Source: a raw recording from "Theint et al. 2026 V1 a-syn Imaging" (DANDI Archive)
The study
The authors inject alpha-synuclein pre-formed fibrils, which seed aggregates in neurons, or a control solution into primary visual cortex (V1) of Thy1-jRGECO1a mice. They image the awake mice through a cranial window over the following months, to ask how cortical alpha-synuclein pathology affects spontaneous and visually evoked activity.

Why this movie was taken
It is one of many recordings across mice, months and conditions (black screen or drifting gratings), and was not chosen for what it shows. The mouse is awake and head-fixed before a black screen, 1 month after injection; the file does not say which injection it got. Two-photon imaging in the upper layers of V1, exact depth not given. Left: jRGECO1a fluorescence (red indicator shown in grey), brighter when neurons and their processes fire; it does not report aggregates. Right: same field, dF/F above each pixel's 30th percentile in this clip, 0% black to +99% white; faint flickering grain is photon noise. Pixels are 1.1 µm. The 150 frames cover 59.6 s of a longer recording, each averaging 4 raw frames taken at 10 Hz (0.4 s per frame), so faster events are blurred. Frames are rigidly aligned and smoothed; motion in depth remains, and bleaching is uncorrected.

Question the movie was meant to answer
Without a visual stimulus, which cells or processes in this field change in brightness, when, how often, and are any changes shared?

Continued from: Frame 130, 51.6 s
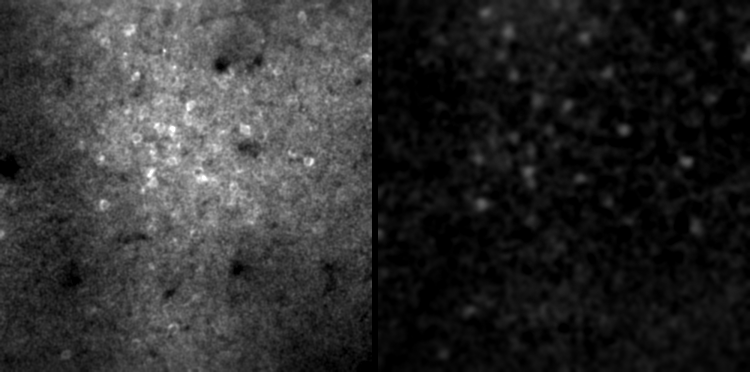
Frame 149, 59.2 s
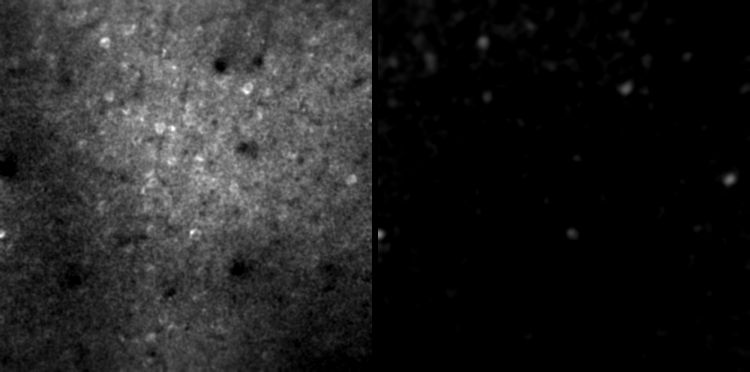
Firing passes between individual neurons while pooled activity stays weak or patchy, and by 59.2 s the network is quiet again. At 52.4 s a left-edge soma reaches the top of the dF/F range and one just below the paired dark gaps is strong, both for about a frame. The soma just above the central vessel-like gap is moderately raised at 52.8 to 53.2 s, undetectable from 54.0 s, and strong at 58.0 to 58.4 s. As it disappears, a far upper-left soma appears and stays strong from 53.6 to 55.2 s, with the lower-right soma seen at 26.0 s weakly raised beside near-floor neuropil. Between 53.2 and 53.6 s the resting profiles switch almost completely, toward a pattern seen when those two cells were active before. The exchange is therefore probably the imaging plane returning to an earlier depth as much as new firing.

A soma left of the central gap then stays strong from 55.6 to 56.4 s, probably through sustained spiking. Neuropil returns weakly around 54.8 to 55.6 s, is confined mainly to the right and lower right by 56.8 s, and is at baseline by 57.6 s. This regional rise could reflect local recurrent input, although a tilt of the imaging plane could look similar.

A lower-edge-independent burst on the right side reaches strong signal at 58.8 s. At 59.2 s neuropil is at its floor over most of the field, yet scattered somata below the paired dark gaps, below centre and at both side edges remain raised.

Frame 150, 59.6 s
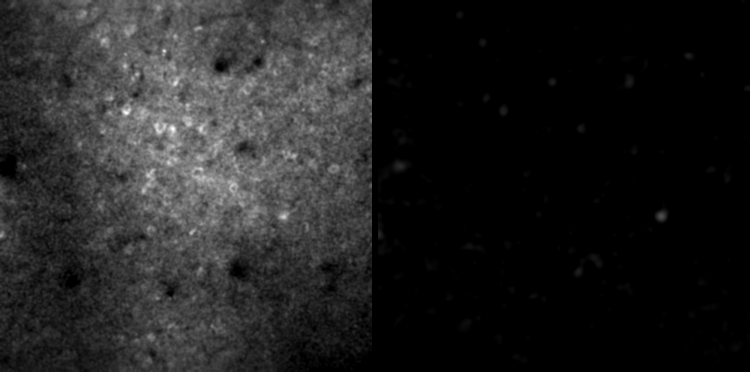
The network ends the clip quiet, with activity still turning over among single neurons. A soma right of centre in the lower half, undetectable at 59.2 s, is weakly raised at 59.6 s and is now the clearest active cell, probably after a spike or two. The somata raised at 59.2 s nearly all drop out: the one below the paired dark gaps is left as a dim ring, and those below centre and at both side edges fall to near baseline. The faint upper-left neuropil also fades, so pooled input stays very low.

The indicator is fast enough for weak signals like these to clear in one 0.4 s step once firing stops, although other resting rings sharpen at the same time and a small depth shift may contribute. Across the clip, single neurons fired in staggered bouts, mostly brief, while neuropil rose in shared waves that lasted from under a second to several seconds and recruited only some of them. Neither pattern reveals which injection this mouse received.

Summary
Excitatory neurons in upper V1 stay intermittently active without a visual stimulus. Spikes admit calcium, which brightens jRGECO1a in somata; neuropil reports pooled dendrites and axons. Recurrent, thalamic and arousal-related inputs probably sustain this activity.

Firing was sparse and kept moving between cells: typically two somata, and at most nine, stood more than 40% dF/F above their surroundings in one frame. A lower-right soma stayed at the top of the range from 3.6 to 5.2 s and returned at 9.2 and 26.0 s, a soma near the upper right edge was at the top from 0.4 to 2.0 s and at 8.4 s, and one just above the central vessel-like gap was active around 1, 22.4, 42.4, 46.8, 53 and 58.4 s. Neuropil rose across the field at 3.2 s, 6.8–8.8 s with a gap at 8.0 s, 16.0–20.4 s, 34.0 s and 50.8 s. The 34.0 s wave collapsed within about 0.8 s, while the 16–20 s rise lasted over 4 s. Around 10.4–11.2, 13.6 and 28.0–28.8 s nearly the whole field was quiet. The indicator clears within a few tenths of a second, so most abrupt losses need only a stop in firing. However, around 6.8, 9, 25–26, 44 and 53.4 s the resting profiles changed as well, so the plane probably moved in depth.

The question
The movie answers this partly. Scattered somata changed most, in staggered turns; most crossings of 40% lasted a single 0.4 s frame, and sustained firing of 1–2 s or more was confined to a few cells. About 76 positions crossed that level at least once and roughly half of these more than once, but true rates are uncertain because depth shifts hide and reveal cells. Neuropil changes were shared: five broader rises in a minute, plus weaker or regional ones, and common quiet periods. More somata were active when neuropil was high, but only moderately so (correlation 0.4). The 50.4–50.8 s step shows the fastest wave, with some somata rising and others left out. Shared firing among small groups is less certain. The clip cannot identify the injection or show an effect of alpha-synuclein.

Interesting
1. Similar sets of somata recurred together when the resting background returned to an earlier pattern: the far upper-left and lower-right cells were lit together around 4, 9.6, 26 and, weakly for the second, 53.6 s. A changing imaging depth is the simplest explanation; a recurring assembly that includes small processes is another. Confidence is moderate that depth contributes. Volumetric imaging with a calcium-insensitive label would separate them. It also weakens the idea that these cells fire independently of the neuropil.

2. The soma above the central gap was repeatedly strong, but so were several others; the far upper-left soma crossed 40% ten times. A small, unusually active subset could reflect normally skewed firing rates, hyperexcitability, or simply which cells lie in the plane most often. Confidence is low about the cause. Depth-corrected tracking over days, compared between injection groups and followed by aggregate staining, could distinguish these.

3. Neuropil peaks at 16.8, 34.0 and 50.8 s were about 17 s apart, though the large 3.2 s rise and the 6.8–8.8 s ones break the pattern. A slow arousal rhythm is possible. Confidence is low, since so few cycles barely exceed what random slow fluctuations give. Longer recordings with pupil and running measurements, plus a calcium-insensitive red label to detect motion and blood-volume effects, would test it.

